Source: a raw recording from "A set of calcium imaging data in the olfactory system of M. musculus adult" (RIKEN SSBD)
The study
The authors use in vivo two-photon GCaMP imaging at several levels of the adult mouse olfactory system (sensory neurons, their axon terminals in glomeruli, mitral/tufted cells) to compare activity during nasal airflow and during odors at several dilutions.

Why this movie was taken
It is one trial of a valeraldehyde series; the file name suggests field of view 3. The mouse is tracheotomized, with artificial sniffing, one cycle per 0.6 s (inferred). GCaMP3 reports calcium in mitral/tufted cells, inferred to be dendrites in glomeruli. Odor is valeraldehyde 1:100 (inferred from the file label) for 12 s; onset near 55 s is inferred from sampled trials of the series, not recorded, so odor would end near 67 s. Both panels show the same 286 x 24 µm strip. Top: fluorescence in gray. Bottom: dF/F against the 48-53 s mean; black no change, red +30%, yellow +80%, white +150% or more, blue -25%, cyan -50%. Frames are 0.096 s apart, each the mean of 3 scans, covering 48.0-75.9 s of an 81 s recording. The dF/F is blurred by 4 µm, detector offset is not subtracted, and motion and bleaching are uncorrected. There is no breathing trace, and the trial was not chosen for its content.

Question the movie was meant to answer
Does mitral/tufted calcium signal change around the odor period, where in the strip, and does it follow the sniff cycle?

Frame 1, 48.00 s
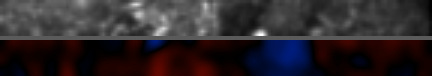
Mitral and tufted cells are the output neurons of the olfactory bulb. In the mouse, each typically sends one apical dendrite into a single glomerulus, where its tuft receives glutamate from sensory axons that share one odorant receptor. Periglomerular and short-axon cells shape that input, so neighbouring glomeruli can be excited, suppressed or unaffected by the same odor. Sensory neurons can also respond to airflow itself, so artificial sniffing may drive rhythmic calcium entry even in clean air. GCaMP3 reports that calcium, though its slow decay blunts each 0.6 s cycle. Valeraldehyde, expected near 55 s, will test whether odor adds to, reshapes or suppresses this activity.

The dendrites are now in their pre-odor state, and their calcium is uneven. The resting fluorescence shows bright, textured neuropil, probably dendritic tufts, separated by darker gaps. One compartment about 30 µm wide, beside the brightest spot, sits roughly 5-12% below its own baseline mean, while the brighter neuropil across the dark gap is about 5% above its mean. The low compartment is probably part of one glomerulus caught between sniff-driven peaks, since its edges are fairly sharp; a single frame cannot separate this from slow drift, spontaneous activity or tissue motion.

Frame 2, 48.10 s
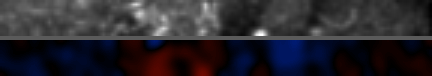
The dendrites remain in their pre-odor state, and the two contrasting territories keep their signs. The compartment beside the brightest spot still sits below its baseline mean, and the bright neuropil across the dark gap stays modestly above its own. Persistence over two frames makes single-frame noise a less likely cause of this contrast. It fits separate glomerular tufts at different points of a slower calcium fluctuation, although drift or tissue motion could also hold such a pattern for 0.1 s.

The neuropil at the far end, beyond the bright tufts, slips from slightly above to slightly below its mean. That probably isn't a real fall in dendritic calcium: the change is small and patchy, and GCaMP3 typically takes several hundred milliseconds to decay, so frame-to-frame noise or slight motion explains it better. At about one-sixth of a sniff cycle, this interval is too short to show whether any region follows the airflow.

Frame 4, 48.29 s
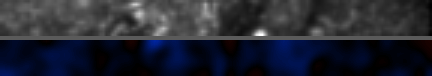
The dendrites in the bright neuropil lose their modest excess of calcium signal within about 0.2 s, going from roughly 5% above their baseline mean, with patches near 10%, to about 3% below it. Most of the drop comes in the first 0.1 s, and it continues into the next frame. It spans a patch about 70 µm wide that ends near the dark gap, so these dendrites probably share an input, perhaps within one glomerulus. The tuft outlines hold their positions, which argues against sideways motion, but a small focus shift remains possible.

A likely reading is GCaMP3 decaying after a small sniff-driven or spontaneous calcium rise. A change of about 8 points in 0.2 s is within the reach of this sensor, which decayed over about 0.2 s in beating heart cells [PMC4630588], but a third of a sniff cycle cannot establish rhythm. The compartment beside the brightest spot stays low, so the two territories do not change together. The earlier suggestion of a slower fluctuation no longer suits the bright neuropil, which changes within a single sniff cycle.

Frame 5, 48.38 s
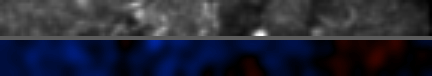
The dendrites show no unified response: the bright neuropil and the far end beyond it now sit about 6% below baseline, while a territory on the other side of the low compartment begins to rise, to about 2% above its own mean overall and 5% in its strongest patches. That rise is patchy and appears within 0.1 s. GCaMP3 can rise faster than it decays, so a small sniff-driven or spontaneous calcium entry into a separate glomerular tuft is possible.

Tissue motion is not needed to explain it. The curved process in the rising territory keeps its usual contrast, the loop-like process beside the bright tufts fades only as much as the neuropil around it, and the tufts stay within about 0.2 µm of their places. A very small focus shift cannot be excluded at this amplitude. The compartment beside the brightest spot remains low but a little less so, and a return of these changes near 0.6 s intervals would be needed to suggest sniff coupling, though breathing-locked motion could repeat too.

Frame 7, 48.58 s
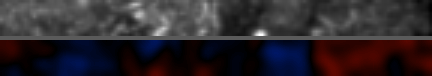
The dendrites beyond the low compartment, on the side away from the bright neuropil, now share a small signal rise. What began as patches fills most of an 80 µm territory within 0.1 s and then holds at roughly 10% above its mean. It stops sharply at the dark seam bordering the low compartment, and the curved process keeps its general shape. Those features make a shared calcium rise, perhaps within one glomerular tuft, more plausible than before, although a small focus shift in this dim tissue could still contribute.

The low compartment remains about 10% below its mean. Having stayed low in the frames across nearly one 0.6 s cycle, it no longer suits my first suggestion of a trough between sniff-driven peaks; slower activity or drift fits better. The bright neuropil and the far end return patchily toward baseline, a change too small and uneven to call activation. One rise cannot show sniff coupling.

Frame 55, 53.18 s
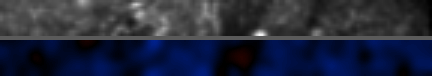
The mitral/tufted dendrites already carry a weak rhythm in clean air, and the compartment beside the brightest spot has shown one slower calcium rise. The territory beyond it rises and falls by about 3%, occasionally peaking at +6-7%, close to once per 0.6 s cycle, which fits weak airflow-driven sensory input. The bright neuropil carries a similar ripple with a slight lag. Respiration-locked activity in the bulb is known to arise mainly from the mechanosensitivity of sensory neurons [PMC8007577], though breathing-locked motion could add to a ripple this small.

The compartment climbs from about 8% below its mean at 50.2 s to 20% above by 51.2 s, stays there for about 0.4 s, and falls to 11% below by 52.6 s. The bright neuropil peaks near +10% twice over the same period. This up-and-down course argues against one-way drift or bleaching and favors a spontaneous or slowly varying glomerular drive, since it outlasts a sniff.

Over the last 0.2-0.3 s the territory, the bright neuropil and the far end all dip to about 4-7% below their means, erasing the compartment's contrast. The curved process dims only in step with its surroundings, so this looks more like a shared trough of the rhythm than a focus shift or inhibition of several glomeruli at once.

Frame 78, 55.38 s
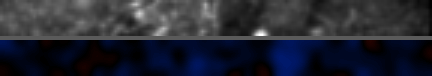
The mitral/tufted dendrites show no net calcium rise by 55.38 s, although odor may already be arriving. The compartment beside the brightest spot falls from about 4% above its mean at 54.6 s to 12% below at 55.1 s, then begins recovering. The bright neuropil dips with it, from about +3% to -8%, and recovers to about -4%. Meanwhile the territory beyond the compartment keeps its small ripple, peaking near 53.9, 54.5 and 55.2 s, and the far end edges up briefly.

Odor-evoked inhibition is possible near the inferred onset, but the compartment was as low at 48.8 and 52.9 s, before odor, so this dip is not evidence for it. It looks like another of the compartment's irregular pre-odor fluctuations. A small focus shift may add to the dip in the bright neuropil, because the loop-like process briefly loses some contrast as it falls, but the tufts move sideways by no more than about 0.2 µm and the curved process is unchanged apart from its brightness. The territory's peaks fit the sniff cycle; the compartment's course does not repeat with it.

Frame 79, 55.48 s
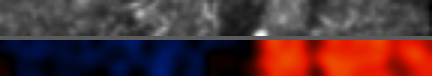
The mitral/tufted dendrites on one side of the dark gap now take up calcium together, the first large rise in this movie and probably the start of the valeraldehyde response. Within 0.1 s, the low compartment beside the brightest spot goes from about 8% below its mean to roughly 37% above. The territory beyond it climbs from just below baseline to 30-35%. The bright neuropil across the gap stays about 5% low, so the input is selective.

Focus shift alone is unlikely: the rise is several times larger than earlier flicker and stops sharply at the gap, while the bright tufts keep their outlines. Sensory axons probably released glutamate onto these tufts during an early odor-laden sniff, though a burst driven by airflow or arising spontaneously remains possible until the rise persists or repeats.

The two regions rise in the same frame but remain split by a weakly changing seam, so they may be neighbouring glomeruli or parts of one. A weaker band also divides the far territory, making my single-tuft reading less certain.

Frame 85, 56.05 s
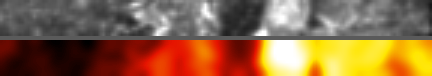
The mitral/tufted dendrites are now strongly excited, and the response spreads to a second territory within about one sniff cycle. The compartment beside the brightest spot passes +80% by 55.57 s and averages about +140% by 55.77 s, with its core at the display limit, then holds. The territory beyond it peaks near +118% at 55.77 s and falls to about +90% by 55.96 s, where it holds. Repeated glutamate release and slow GCaMP3 decay could both keep these signals high.

The bright neuropil across the dark gap rises about 0.2 s later, peaks near +40% at 55.86 s and eases to about +34%, with its tufts near +50%, so my "selective" reading holds for timing and strength, not for which side responds. Its glomerulus probably receives weaker or later sensory input, perhaps through a receptor less sensitive to valeraldehyde. Focus shift is unlikely, because this neuropil and the curved process both brighten where they lie. The far end rises only about 10-15%, then falls back to about +7%. The dark gap's small rise may be scattered light. No second sniff-like step is visible yet.

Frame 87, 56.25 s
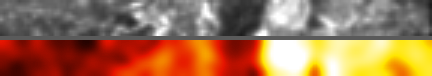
The mitral/tufted dendrites beyond the compartment take up calcium again, probably driven by a second odor-laden sniff. After its slight sag, this territory climbs within 0.1 s from roughly +80-100% to +100-130%, passing +150% in a patch near the curved process, and then holds. The rise comes about 0.67 s after the first one began, close to the 0.6 s cycle given the sampling. This is the second sniff-like step missing until now, though one repeat only suggests coupling. The compartment's zone at or above +150% widens slightly, but the display limit hides any further peak.

The bright neuropil gains only a little, mostly in the next frame, echoing its earlier lag. The far end also rises late, from about +5% to +15-20%, much as it did in the previous cycle. That could be weak sensory drive, scattered light or sniff-locked motion. Stable tuft outlines make motion an unlikely source of the larger rise. Slow GCaMP3 decay probably lets the second input build on the first.

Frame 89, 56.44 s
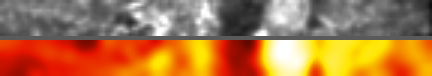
The mitral/tufted territories are now out of step: dendrites across the dark gap keep gaining calcium while those that responded first begin to decline. The bright neuropil climbs from about +42% to +60%, with tufts near +80%, over 0.2 s, and the far end roughly doubles, from +15-20% to about +30-35%. This second rise is larger than in the previous sniff-like cycle and repeats its lag of about 0.2 s, suggesting later-arriving or weaker sensory input that builds on undecayed GCaMP3 signal.

The far end's rise now looks less like scattered light, because the intervening dark gap hardly changes and the strong responders are not brightening.

The territory beyond the compartment falls from about +115% to +80%, and lower near its outer edge. Waning input between sniffs and GCaMP3 decay explain this well: the territory also fell after its first peak, and the curved process dims only as much as its surroundings, so no focus shift is needed. The compartment stays near the display limit, though its brightest zone shrinks.

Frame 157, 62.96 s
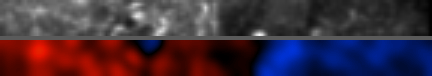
The mitral/tufted dendrites on the two sides of the dark gap have parted company: those that responded first have lost their calcium rise, while those across the gap follow sniff after sniff. The decline starts with the third odor sniff. The territory beyond the compartment peaks at about +76, +48, +30, +18 and +10% on successive cycles and sinks below baseline at about 59.5 s; the compartment beside the brightest spot drops from +145% to baseline by about 58.6 s. By 62.96 s they sit about 16% and 10% below their means, and their steps have shrunk to 1-2%.

The bright neuropil keeps a clear 0.6 s rhythm, its peaks easing from +60% to about +14%, and its latest trough touches baseline. The far end swings between roughly +8% and +25% with little decline. The tufts drift sideways by less than 1 µm, too slowly to make this rhythm.

The first responders shrink cycle by cycle, as expected if strong drive adapts their sensory axons; after a 30 s odor, glomerular habituation was traced mainly to the sensory neurons [PMC4585128]. Presynaptic inhibition of the axons and local inhibition of the dendrites could add to it, and could also push resting calcium down. The compartment was almost this low before odor, so its level alone does not prove suppression. The sharp edge at the dark gap argues against a uniform loss.

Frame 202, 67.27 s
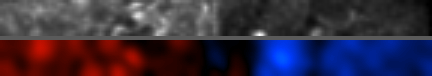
The mitral/tufted dendrites that responded most strongly show no recovery as the inferred odor end near 67 s passes, while those across the dark gap still follow each sniff. The compartment beside the brightest spot averages about 21% below its mean, with its core near 27%, and the territory beyond it about 13% down. The compartment is now below its pre-odor lows of about 14%, and its earlier irregular rises and falls have stopped, leaving it flat to within a few percent. That strengthens the case for suppressed resting activity, probably by reduced sensory release or local inhibition. Slow focus drift remains possible; uniform bleaching fits poorly because the bright neuropil is near baseline.

Since 63 s, the bright neuropil has swung by about 10-15 points in each 0.6 s cycle, peaking at +12-17% until about 66 s, and the far end has peaked at +12-24%. Rhythmic sensory drive is the likeliest source, because these peaks keep the period and timing they had during the strong early response; breathing-locked motion may add a little. Both rhythms now weaken: the bright neuropil's peaks fall to +9% and then +4%, and the far end's to +12%, its trough reaching +3%. That is what the end of odor delivery would produce, though adaptation could do the same.

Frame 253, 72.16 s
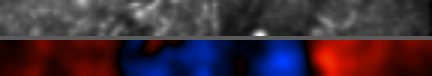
The mitral/tufted dendrites beyond the low compartment have recovered and now fire a calcium transient on every sniff, although the inferred odor end was about 5 s ago. Their territory leaves its floor at about 68.2 s, reaches only -3% on its first small peak at 68.33 s, then peaks at about +18, +31, +37, +41, +44 and +48% at intervals close to 0.6 s, the last at 71.87 s. The troughs climb too, from -10% to about +13%, as GCaMP3 signal builds from one transient to the next. At 72.16 s the territory is falling, near +20%.

This rhythm is about five times larger than the one before odor, so a simple return of clean-air drive does not explain it fully. Sensory axons released from adaptation or inhibition and still receiving traces of odor could produce it; post-odor rebound, with airflow as the trigger, is another possibility. The growth over several sniffs suggests gradual recovery. Motion is an unlikely source, since the curved process stands out only as its territory brightens and the bright spot stays put.

The low compartment stays about 10-20% down, with a ripple of only about 2% that may be light from its neighbour. This separation favors neighbouring glomeruli over my earlier option of parts of one. The bright neuropil is now about 8% low and has lost its rhythm, while the far end stays slightly above baseline.

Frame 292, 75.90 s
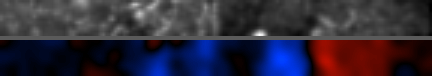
The mitral/tufted dendrites beyond the low compartment are still driven once per sniff about 9 s after the inferred odor end, and the drive is now waning slightly. Since 72.16 s their territory has peaked on every cycle, at about +50% near 72.45 s and then +47, +43, +42, +37 and +36%, the last at 75.52 s, before falling to about +15% by 75.90 s. An unbroken series at 0.6 s rules out an isolated spontaneous burst and makes sniff-locked sensory input the best reading. Residual odor that slowly clears would explain both the large size and the slow decline; recovered sensitivity to airflow could also contribute, and without a breathing trace the link to airflow remains inferred.

The neighbouring low compartment stays about 15-20% down, with only a faint ripple in step, so its glomerulus has probably not regained that input; prolonged adaptation or suppression could hold it there, and slow focus drift may contribute. The bright neuropil stays about 5-9% low without a clear rhythm. The far end slips slightly below its mean, so its odor-period excess is gone. The fall of each transient over about 0.3-0.4 s is compatible with GCaMP3 decay, and the curved process dims only as its surroundings do, so breathing-locked motion is not needed to explain the transients.

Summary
Mitral and tufted cells receive glutamate from sensory axons in glomeruli, while local interneurons shape that input. Before odor, their dendrites carried a weak 0.6 s ripple, about 3% in the territory and the bright neuropil, and the compartment made one slower rise to about +20% at 51.2-51.5 s. At 55.48 s, the compartment and the territory beyond it rose together, to about +140% and +118% by 55.77 s. The bright neuropil followed about 0.2 s later, to +40% and then +60% on the second odor sniff, and the far end reached about +33%.

The first responders then shrank sniff by sniff. The compartment was back at baseline by about 58.6 s and the territory by about 59.5 s, and both sank below it, to about -21% and -13% by 67 s. The bright neuropil and far end instead kept oscillating until about 67 s, the bright neuropil declining and the far end nearly steady; the kymograph site beside the loop-like process peaked near +80% at about 59 s. From about 68.2 s the territory recovered, with one transient per sniff growing to about +50% at 72.5 s and then easing to +36%. The compartment stayed about 10-20% low.

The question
The movie answers most of it. Calcium clearly changes around the inferred odor period, with strong brief responses on one side of the dark gap, weaker lasting ones on the other, and a large post-odor response in the territory. Three further trials of the same field show the same sequence, which makes chance or drift an unlikely source.

The signal follows a 0.6 s cycle: in the territory weakly before odor, strongly in the early response and most clearly afterwards, and in the bright neuropil and far end throughout the odor. The compartment shows it only during its early response. Sideways tuft motion was below 1 µm and slow, so it cannot make this rhythm, though a small breathing-locked focus change could add to the weakest ripples. Without a breathing trace or clean-air trial, the link to airflow and the odor specificity remain inferred.

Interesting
First, the strongest responders fell below baseline while the weaker, later sites stayed active. Strongly driven sensory axons may adapt faster: after a 30 s odor, glomerular habituation was traced mainly to the sensory neurons [PMC4585128]. Inhibition is also possible, since glomeruli with sensitive receptors are often those whose output falls at high concentration [PMC11908152]. I am confident of the divergence, but not its cause. Imaging axon terminals and dendrites together, with GABA receptors blocked, would help separate these.

Second, the territory's post-odor rhythm was about five times its pre-odor rhythm, while its early co-responder, the compartment, stayed low. Traces of odor reaching a recovering, sensitive glomerulus could explain the size; rebound is the alternative. The two regions are probably different glomeruli. Confidence in the event is high and in its cause low. Switching off airflow after odor, or testing weaker dilutions, would distinguish them.

Third, timing carries information. The bright neuropil peaked about 0.2 s after the territory in each odor cycle, and the territory's own peak moved about 0.1 s earlier in the cycle when odor arrived, while the bright neuropil's did not move. That shift is close to one frame but recurred in the other trials. It could give a timing code for odor on top of airflow, which is speculative here. Faster imaging with a breathing trace across concentrations would test it.

